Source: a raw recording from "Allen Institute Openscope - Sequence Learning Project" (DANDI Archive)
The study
Head-fixed mice on a running wheel passively watch three 2 s greyscale natural movie clips (A, B, C) while a multi-plane two-photon microscope images four visual cortical areas at two depths each. Training sessions repeat A-B-C for 50 min, then show about 20 min of random order. The project asks whether cortical neurons come to predict a learned sequence, and whether several areas share this.

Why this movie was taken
It is one of many recordings in the collection, not chosen for its content, and may be uneventful. Awake female mouse 677038 (103 days, Cux2-CreERT2;Camk2a-tTA;Ai93), one earlier training session on record; posteromedial visual cortex (PM), 177 µm deep, 52 min into the session, in the random-order part. GCaMP6f in upper-layer excitatory neurons brightens when a cell fires. Left: fluorescence. Right: same field as dF/F against each pixel's clip median, black 0% to white +37%; drops below the median are not shown. 142 frames over 59.26 s, about 0.42 s apart, 4 raw frames averaged in each; 1.21 µm per pixel; smoothed, motion-corrected. Flickering speckle is noise. Stimuli change every 2 s: grey from before the start, C at 0.8 and 2.8 s, grey 4.8, A 6.8 and 8.8, grey 10.8, C 12.8, B 14.8, and so on to B at 58.8 s. Recorded running speed is 0 cm/s throughout.

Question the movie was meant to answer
Which cells in this field change brightness, when, and does this bear any relation to the clips or grey screen?

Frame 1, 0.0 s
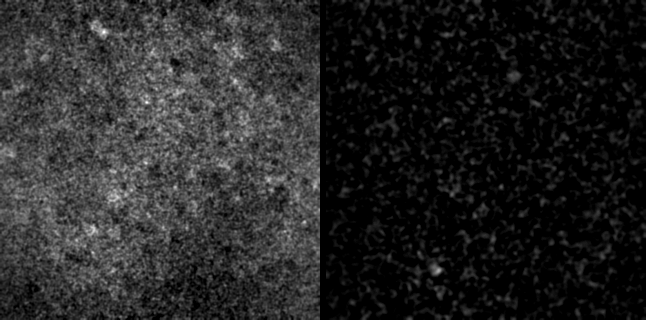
This is a sheet of upper-layer excitatory neurons in PM, a higher visual area that receives input from primary visual cortex. When such a cell fires, voltage-gated channels admit calcium, which binds GCaMP6f and raises its fluorescence. Buffering and pumps then clear the calcium, so in other work with this sensor, brief firing leaves a signal that rises fast and decays over some hundreds of milliseconds. At about 0.42 s per frame, individual spikes merge. Superficial cortex usually fires sparsely, so most somata should be near baseline at any moment. The experiment asks whether particular cells follow clips A, B or C, or the grey screen, once the order is random and a learned sequence no longer predicts what comes next.

The mouse is now still and viewing grey, and the population is mostly quiet. Diffuse fluorescence, probably from dendrites and axons as well as out-of-focus cells, hides most somata; the few steadily bright spots need not be active, since resting brightness also reflects expression. Small dark gaps are probably vessels or unlabelled cell bodies. Against the clip median, only two soma-sized patches stand out: a compact, brighter one, and a fainter, rounder one far from it. Both are probably neurons with raised calcium before any clip, so this activity would be spontaneous, grey-related or left over from an earlier stimulus.

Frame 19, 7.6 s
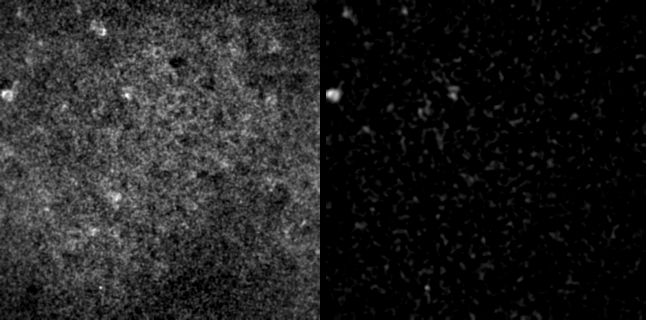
Single neurons fire briefly and in turn, with little overlap, as expected of sparse upper-layer firing. The two cells raised at the start are back near baseline by 1.3 s. Half a second into clip C, two others rise: one in a corner of the field, and one at a steadily bright spot, so that spot does include a responsive cell. A neuron cut off by the field's edge follows strongly at 1.7 s, and all three have faded by 2.5 s. In the second C, a central neuron fires a strong burst at 3.4 s, 0.6 s into the clip, and is silent one frame later, when another cell is raised. Late in the grey screen, a neuron near the edge fires strongly at 6.3 s and the corner neuron at 6.7 s; the corner cell is already clearing its calcium when A has begun. By 7.6 s, 0.8 s into A, a different edge neuron is bright, its dim centre fitting a nucleus that excludes GCaMP6f. Fainter cells accompany it.

The corner cell has now fired in C and in late grey, which argues against strict C preference. The central neuron did not fire in the first C, so any response to that clip is not obligatory. Strong events in grey show that firing here does not require a clip; with so few repeats, links to stimuli remain guesses.

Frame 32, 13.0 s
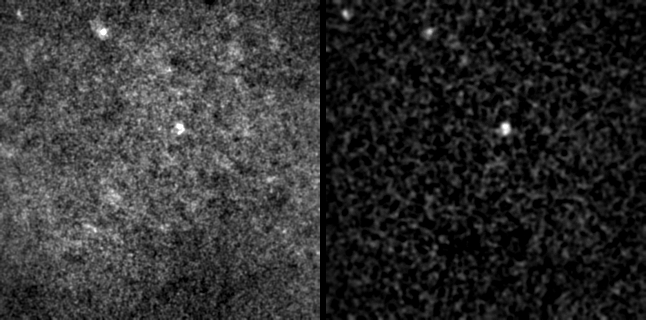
The edge neuron fires again when A is repeated, at nearly the same moment of the clip. It is back near baseline by 8.4 s, begins to rise at 9.2 s and is strongly bright at 9.7 s, 0.9 s into the second A, against 0.8 s into the first. A fainter cell that accompanied it at 7.6 s is raised with it again. Two matching responses are the first sign of a link to clip content here, though two could still coincide by chance. The burst is short, and only a trace is left by 10.1 s. Around it the population is almost silent.

At 12.2 s, 1.4 s into grey, the corner neuron fires strongly, and by 13.0 s its signal has largely decayed, as expected once firing stops and calcium is cleared. This is its second strong burst late in a grey screen, with only weaker activity early in C, so it does not look selective for a clip; it may be driven by grey or fire spontaneously.

At 13.0 s, just after C starts, the central neuron that fired in the second C is bright again, and the steadily bright cell is modestly raised, as it was early in the first C. The central neuron was still at baseline at 12.6 s, so its firing began close to C's onset.

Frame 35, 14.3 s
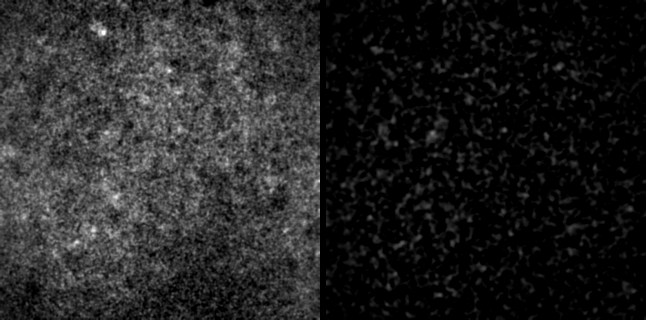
The central neuron fires a short, strong burst early in C, then stops while the clip is still running. Its signal climbs from 13.0 s to beyond the +37% display limit at 13.4 s, so spiking probably continued well after C began at 12.8 s. By 13.9 s only a faint signal remains, and by 14.3 s the cell is almost at baseline, as expected when calcium is cleared with no further firing. It fired a similar burst 0.6 s into the second C but none in the first, so it may respond to an early feature of C on some presentations and not others; with two of three, chance remains possible.

The steadily bright cell's modest rise fades by 13.9 s, although the cell still stands out in raw fluorescence; that brightness reflects resting signal or expression. The corner neuron is also back at baseline. With 0.5 s of C left, no neuron in the field shows clear activity.

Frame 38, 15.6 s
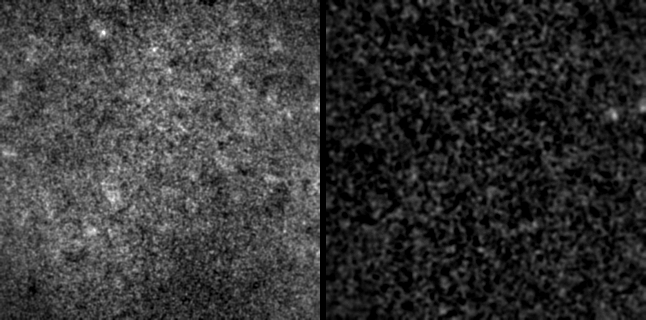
Neuropil across the whole field probably becomes more active once C gives way to B at 14.8 s, and two neurons then rise against it. Diffuse signal is low at 14.7 s, higher at 15.1 s and higher again at 15.6 s. Because the rise is shared by the whole field rather than confined to somata, it probably reflects many dendrites and axons carrying input driven by the new clip. Screen light reaching the detector or a slight focus shift could also lift the whole field, and this is only the first B.

At 15.6 s, 0.8 s into B, a compact neuron and a second one cut off by the field's edge are both modestly raised, well below the central cell's burst in C. Neither stood out at 14.7 s, so they probably began firing after B started. They could share input from B, but one coincidence does not show tuning. A weak rise in another part of the field at 15.1 s is gone one frame later and may be noise.

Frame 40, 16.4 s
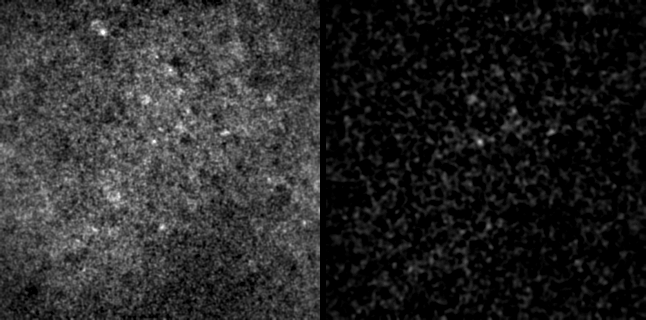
The shared signal wanes while B is still playing, and activity passes to other cells. Diffuse fluorescence is still raised at 16.0 s but lower at 16.4 s, 1.6 s into B, so any neuropil response was transient; adaptation or changing clip content could explain that. Both neurons raised at 15.6 s are back near baseline one frame later, which suggests very brief firing, though rises this small soon sink into the noise.

At 16.0 s a neuron near another edge is weakly raised, and only a trace remains at 16.4 s. By then a few small, loosely clustered spots near the middle of the field are modestly raised, the clearest compact and probably a cell. They could be neighbours sharing input from a late part of B. However, several spots also look crisper in raw fluorescence as the background dims, so a slight focus shift may contribute to both changes. A repeat of B is needed to tell these apart.

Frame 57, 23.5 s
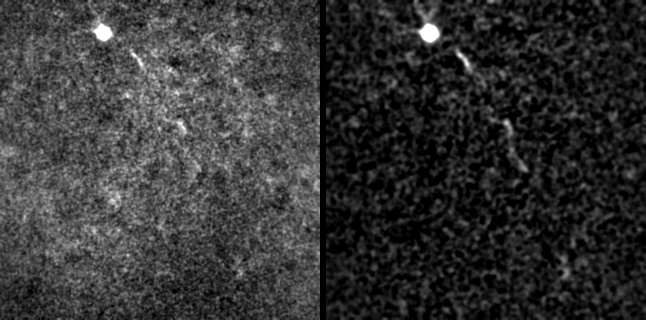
The steadily bright neuron near the field edge, modestly raised in two earlier presentations of C, now fires two strong bursts, probably enough to carry calcium entry far into its processes. Its soma is near baseline at 20.2 s, already saturated with its process lit at 20.6 s, broader at 21.0 s, only faintly raised at 22.3 s, bright again at 23.1 s and largest at 23.5 s, so calcium was largely cleared between bursts. The first burst probably began late in one presentation of A, before the repeat started at 20.8 s; the second began within about half a second of B's onset. Aligned segments running from the soma across much of the field light up with both bursts, more strongly in the second, so they are probably one dendrite dipping in and out of focus, invaded by back-propagating spikes; an axon is possible.

Elsewhere, two cells rise at 16.8 s as B gives way to grey, and others at 17.7 and 18.9 s; all fade. The edge neuron seen in the first two presentations of A fires weakly at 19.3–19.8 s and clearly at 21.4 s, so it has now responded to all four, each time 0.5–1 s into the clip. That makes a response to A likely.

Diffuse signal follows a course that differs between clips: in A it is high only at the start and then low, while in B it again peaks near 0.7 s. Shared neuropil input could do this, but so could screen light.

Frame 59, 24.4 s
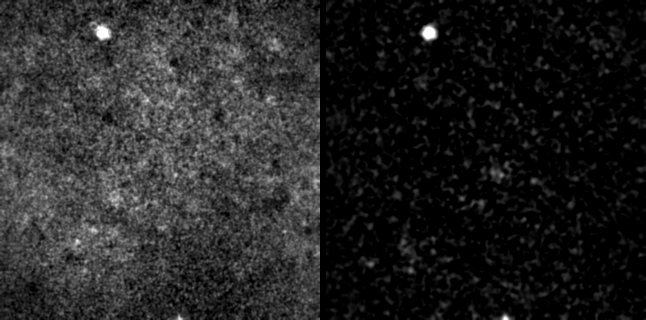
The strongly firing neuron clears calcium from its processes well before its soma. The aligned segments, and the short branches on the soma's other side, are lost in the noise by 24.0 s, while the soma stays beyond the display limit through 24.4 s, its saturated area shrinking by more than half. The unsaturated margin of the soma has lost only about 30% of its rise by then, so the difference is not just a product of the display limit. Thin processes have more membrane per volume, so pumps can empty them quickly, and their smaller signal sinks into the noise sooner. Firing probably slowed after 23.5 s, although a few further spikes are possible. A slight focus shift could also help hide the processes.

Between 24.0 and 24.4 s, a second cell, cut off by the opposite edge, brightens sharply, probably a new burst 1.6 s after the last stimulus change, though a small shift could bring an already bright cell into view.

Diffuse signal falls over the same interval, so the high level at 23.5 s was again transient. Faint patches elsewhere barely exceed the noise.

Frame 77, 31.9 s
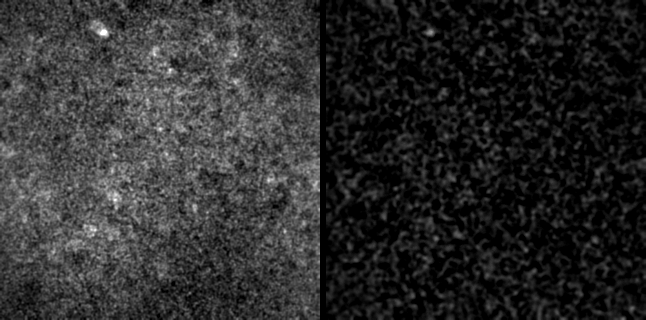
The strongly firing neuron lets its calcium fall, then fires again twice before it has cleared. Its soma is still near the display limit at 25.6 s and weaker by 26.5 s; it brightens at 27.3 s, half a second into C, without a clearly lit process, and then bursts much more strongly at 28.6 s, when the long dendrite-like segments light up again. That frame lies at the end of C, and even if its average extends past the change at 28.8 s it leaves little time for visual delay and sensor rise, so the burst probably began before A did. A new stimulus is therefore not needed to drive this cell. The segments are almost dark by 29.0 s while the soma stays saturated; by 31.9 s it is only faintly above baseline.

The central neuron fires at 27.3 s and saturates at 27.7 s, its third burst, and each has come 0.2–0.9 s into a presentation of C. The edge neuron is weakly raised at 29.4 s, 0.6 s into A, so it has now responded to all five presentations of A. Other cells take brief turns: an edge neuron and a weaker neighbour at 25.6 s, and a neuron with a ring-like soma at 29.4 s.

Diffuse signal is low at 29.4 s, as it was at this point in most earlier presentations of A, and raised at 31.5–31.9 s, as in earlier presentations of B. It therefore depends on the clip rather than following every change alike.

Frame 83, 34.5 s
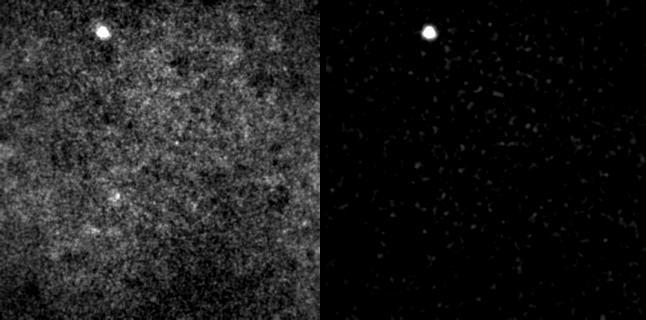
The strongly firing neuron bursts again, this time with its onset close to a stimulus change. Its soma is near its lower level at 32.4 and 32.8 s, then beyond the display limit at 33.2 s, so calcium entry began within about half a second of C's onset at 32.8 s. That fits a response to new visual input, but its bursts late in A and late in C began without one, so coincidence remains possible. Its processes light up at 33.2 s and are almost lost by 33.6 s, while the soma stays saturated and only shrinks after 33.6 s, repeating the faster decline seen after 23.5 s. A small spot with a thin tail at 33.2 s lies on the course lit in its earlier bursts, so it probably belongs to this cell's dendrite.

The central neuron is still at baseline at 33.2 s, saturates at 33.6 s, 0.8 s into C, fades at 34.0 s and is gone by 34.5 s. All four of its bursts have now come in the first second of C, and none in A, B or grey, although it was silent in the first C. That suggests a variable preference for an early part of C.

Diffuse signal rises at 33.2 and 33.6 s, then falls, as in earlier presentations of C, possibly as shared input wanes; screen light remains an alternative.

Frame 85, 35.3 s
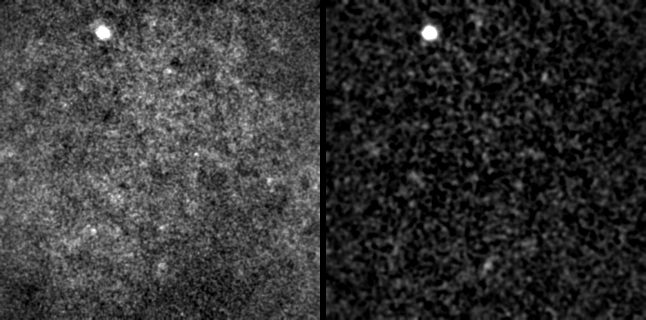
The strongly firing neuron adds spikes just after B starts at 34.8 s, before its previous burst has cleared. Its soma shrinks from 34.5 to 34.9 s, then widens again by 35.3 s; the soma's margin, taken above its own surroundings, nearly doubles in that step. Passive calcium clearance would not produce this, and a rise in the shared background alone would not either. Its processes are at most faintly lit, so the new firing was probably modest. This is the second change in a row followed by a rise in this cell, and it also fired soon after B began at 22.8 s, which modestly strengthens a link to new visual input; no such rise followed B's start at 14.8 or 30.8 s.

Diffuse signal also rises across the whole field, little by 34.9 s and clearly by 35.3 s, as in the three earlier presentations of B, and may reflect shared neuropil input. The tissue does not move sideways at this point, though a slight change of focus or screen light could contribute to the background.

A weak soma-sized patch appears far from that cell at 35.3 s, probably another neuron, but it barely exceeds this raised background.

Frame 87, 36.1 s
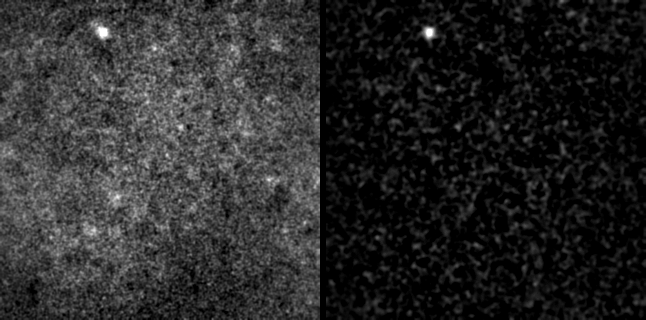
The strongly firing neuron has probably stopped or slowed its firing and is clearing calcium while the same stimulus continues. Its saturated soma shrinks slightly by 35.7 s and clearly by 36.1 s, 1.3 s after the change, leaving a small core still beyond the display limit. The signal at the soma's margin, above its surroundings, drops by almost half in these 0.8 s and is back where it stood before the extra firing. The long dendrite-like segments stay dark, so nothing suggests another large burst, although a few spikes could be hidden by saturation.

Diffuse signal falls over the same 0.8 s, so any shared neuropil input was again transient. Soma and background rose and fell together, but the soma changed far more than its surroundings, so a field-wide rise does not account for it; a brief focus shift is harder to rule out.

The weak, distant patch is gone by 35.7 s, so it was either very brief firing or noise. No other neuron is clearly active, and the population is back to sparse firing.

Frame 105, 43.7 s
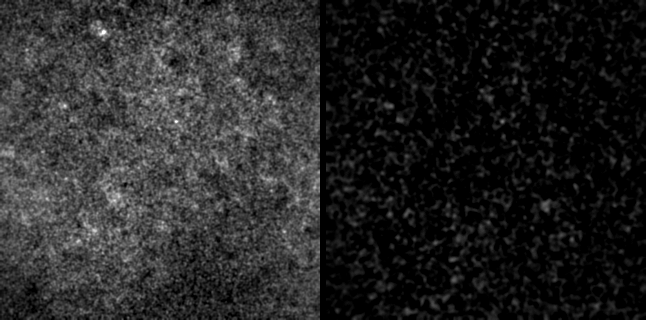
The strongly firing neuron clears its calcium and stays quiet while other cells take brief turns. Its soma drops from saturation to a faint trace by 37.4 s and is near baseline from 38.7 s onward. It does not fire in response to the changes at 36.8, 38.8, 40.8 and 42.8 s. This argues against a response to every change; it may depend on stimulus or internal state.

Edge neurons fire at 36.6 s and, strongly, at 37.8 s. At 41.2 s, 0.4 s into A, two neighbouring neurons are raised together with weaker, scattered patches, so shared input is possible. At 41.6 s the edge neuron that follows A is raised again, weakly, making six of six presentations, and a cell elsewhere fires beside a weaker neighbour. At 42.0 s, 1.2 s into A, a different neuron saturates with a short process lit; it is still bright at 42.4 s and near baseline by 43.3 s, so its firing was brief. The central neuron stays silent in the two presentations of C, so its link to that clip is not reliable.

Diffuse signal peaks 0.3–0.7 s into each C and falls to its lowest late in C and late in A (38.7 and 42.4 s), then climbs slowly in grey. The repeatable course strengthens the case that it is tied to clip content, through shared neuropil input, screen light or both.

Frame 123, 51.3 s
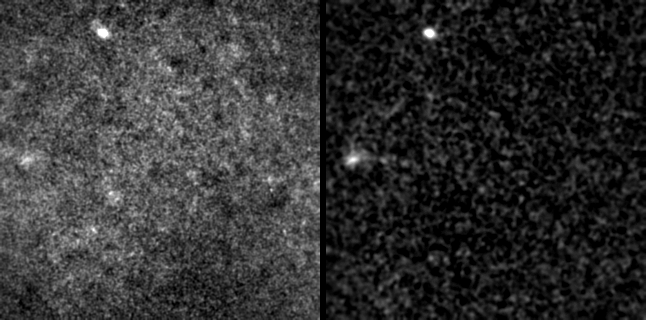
The strongly firing neuron breaks its long silence with another large burst, then clears slowly while other cells take brief turns. Its soma is at baseline at 48.3 s, saturated at 48.8 s with a thin process lit beside it, and largest at 49.2 s, when the long segments and short branches light up again. The onset falls right on the change from A to C at 48.8 s, so it may have begun just before or just after it. By 49.6 s the processes are dark, while the soma's margin takes about 1.7 s to lose half its rise, again clearing more slowly.

The edge neuron that follows A fires at 47.5 s, 0.7 s into the clip, and has now responded to all seven presentations. The neuron that fired late in the previous A rises at 47.9 s and more at 48.3 s, again over 1 s into the clip, so different cells may mark different moments of A. A neuron near the edge that was raised in earlier presentations of C is active at 45.4–45.8 s and again, with a faint trail that may be its process, at 51.3 s, both in C. Other cells saturate once, at 47.1 and 50.0 s.

Diffuse signal is high at 45.0 and 51.3 s, early in C, but low at 47.5 s, as it usually is by this point in A; the difference follows the clip rather than contradicting a link.

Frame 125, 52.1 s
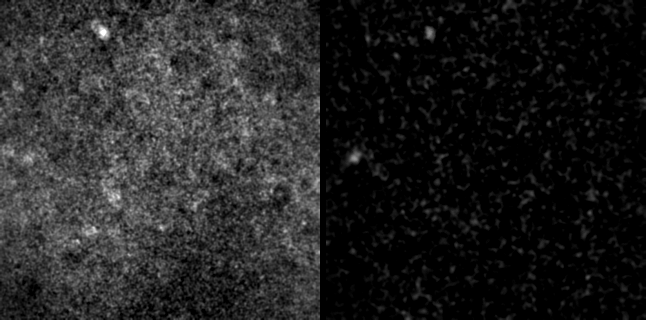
Both active neurons are now clearing calcium, probably because they have stopped or slowed firing while the same stimulus continues. The strongly firing neuron's saturated soma shrinks to a small core by 51.7 s and is only a weak rise by 52.1 s, although it remains bright in raw fluorescence because of its resting signal. The display limit hid the early part of this decay, so the quick final drop need not mean faster clearance.

The neuron near the edge stays bright and looks rounder at 51.7 s, then fades by 52.1 s, 1.3 s after the change, so its firing was probably confined to the early part of the stimulus. Its faint trail is already lost at 51.7 s, which fits a thin process emptying first but could also be noise.

Diffuse signal falls steadily too, repeating the decline late in a stimulus. Some soma outlines look crisper in raw fluorescence as it dims, so a slight focus shift may add to all these declines. No new cell is clearly active.

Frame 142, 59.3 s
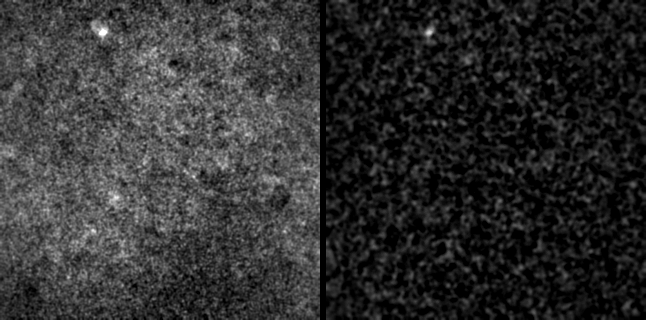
The population stays sparse, and no large somatic burst appears until the strongly firing neuron begins to fire again just after B starts. Its soma is near baseline from 54.2 to 58.8 s, then shows a modest, compact rise at 59.3 s, 0.5 s after the change, with no lit processes. The soma rises well beyond its surroundings, so a few spikes are likely, but the recording ends before a burst could develop. It also fired early in the B's at 22.8 and 34.8 s but not at 14.8 or 30.8 s, so B does not drive it reliably. The other neuron, near the edge, has finished clearing by 53.4 s.

Small bright points at 54.6 and 57.2 s, and one with a faint curved trail at 58.0 s, are mostly narrower than somata and fade quickly. They may be active dendrites or axons crossing the plane, or noise.

Diffuse signal rises in C and again, most strongly, as B starts at 59.3 s, with screen light or focus still possible contributors. Across the clip, most cells fire in brief, unrepeated turns. The clear exception is the edge neuron, active in all seven presentations of A and in none of the other stimuli to more than a trace; without an A in this last stretch, it is silent. The central neuron fired only in C, but in four of eleven presentations.

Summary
These upper-layer PM neurons fire sparsely: spikes admit calcium, GCaMP6f brightens, and the signal fades as calcium is cleared. At 0.0 s, during grey, only two cells are raised; others then take brief turns, most fading within a second or so. Some turns recur with the stimulus. An edge neuron fires in every A, 0.5–1 s after onset (for example 7.6, 9.7, 21.4 and 47.5 s), and a central neuron bursts at 3.4, 13.4, 27.7 and 33.6 s, always in C. From 20.6 s one steadily bright neuron near the edge dominates. It bursts around 20.6, 23.1, 28.6, 33.2 and 48.8 s, with smaller rises at 27.3, 35.3 and 59.3 s, and is quiet from about 38.7 to 48.3 s. Large bursts also lit its processes, probably dendrites invaded by back-propagating spikes, which dimmed before the soma. Diffuse signal follows a repeatable course for each clip, with little change in grey, probably partly from shared neuropil input, though screen light or focus could contribute.

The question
Yes for one cell, and probably for a few more. The edge neuron responds to all seven presentations of A (rises of 9–45%) and shows no more than a trace in the other stimuli, which is very unlikely by chance even after searching the whole field. The central neuron fires only in C, but in four of eleven presentations, all before 34 s. Weaker cases are a neuron near the edge active in four or five presentations of C, and one that fires strongly late in two presentations of A (42.0 and 48.3 s). Firing does not require a clip: the corner neuron's largest bursts come late in grey (6.7, 12.2 s), with weaker ones early in C. The strongly firing neuron fits no clip: its bursts at 20.6 and 28.6 s probably began before a stimulus change, others just after one, and it ignored every change between 36.8 and 46.8 s. About a minute of random order gives clip preference for a few cells but does not test sequence prediction.

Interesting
1. One cell in the field follows A on every presentation while most cells fire in unrepeated turns, and its response varies fivefold. In mouse primary visual cortex, a few highly responsive cells can represent a natural image reliably despite such variability [PMC7018721]. Confidence that it follows A is high; what feature of A drives it, and whether training matters, is unknown. Compare its response to A in the ordered A-B-C part of the session and before training.

2. The dominant neuron's processes dim within about 0.4 s while its soma stays bright (after 23.5, 33.2 and 49.2 s). The unsaturated margin of the soma loses only about a tenth to a quarter in that time, so the display limit does not explain it. Thin dendrites may clear calcium faster, or their smaller signal may reflect less calcium or indicator saturation in the soma; I am confident of the difference, not of its cause. Measure raw traces, and trace the cell in a z-stack to confirm which processes belong to it.

3. The field-wide signal depends on the clip: in A it peaks at once and drops to about 3% below its median, in B it peaks near 0.7 s at about 3% above, in C it peaks at about 0.5 s, and in grey it is nearly flat. Two other sessions from this mouse, in PM and in a neighbouring area, show the same courses; one from another mouse does not. In mouse primary visual cortex, neuropil responds more reliably than nearby cells [PMC5519560]. The change is larger where resting fluorescence is higher, and one presentation of A (8.8 s) kept a high signal longer, both of which count against screen light alone. Confidence that the signal is clip-locked is high, that it is neural only moderate. Record the same stimuli with the laser off, and track focus with a calcium-insensitive label.

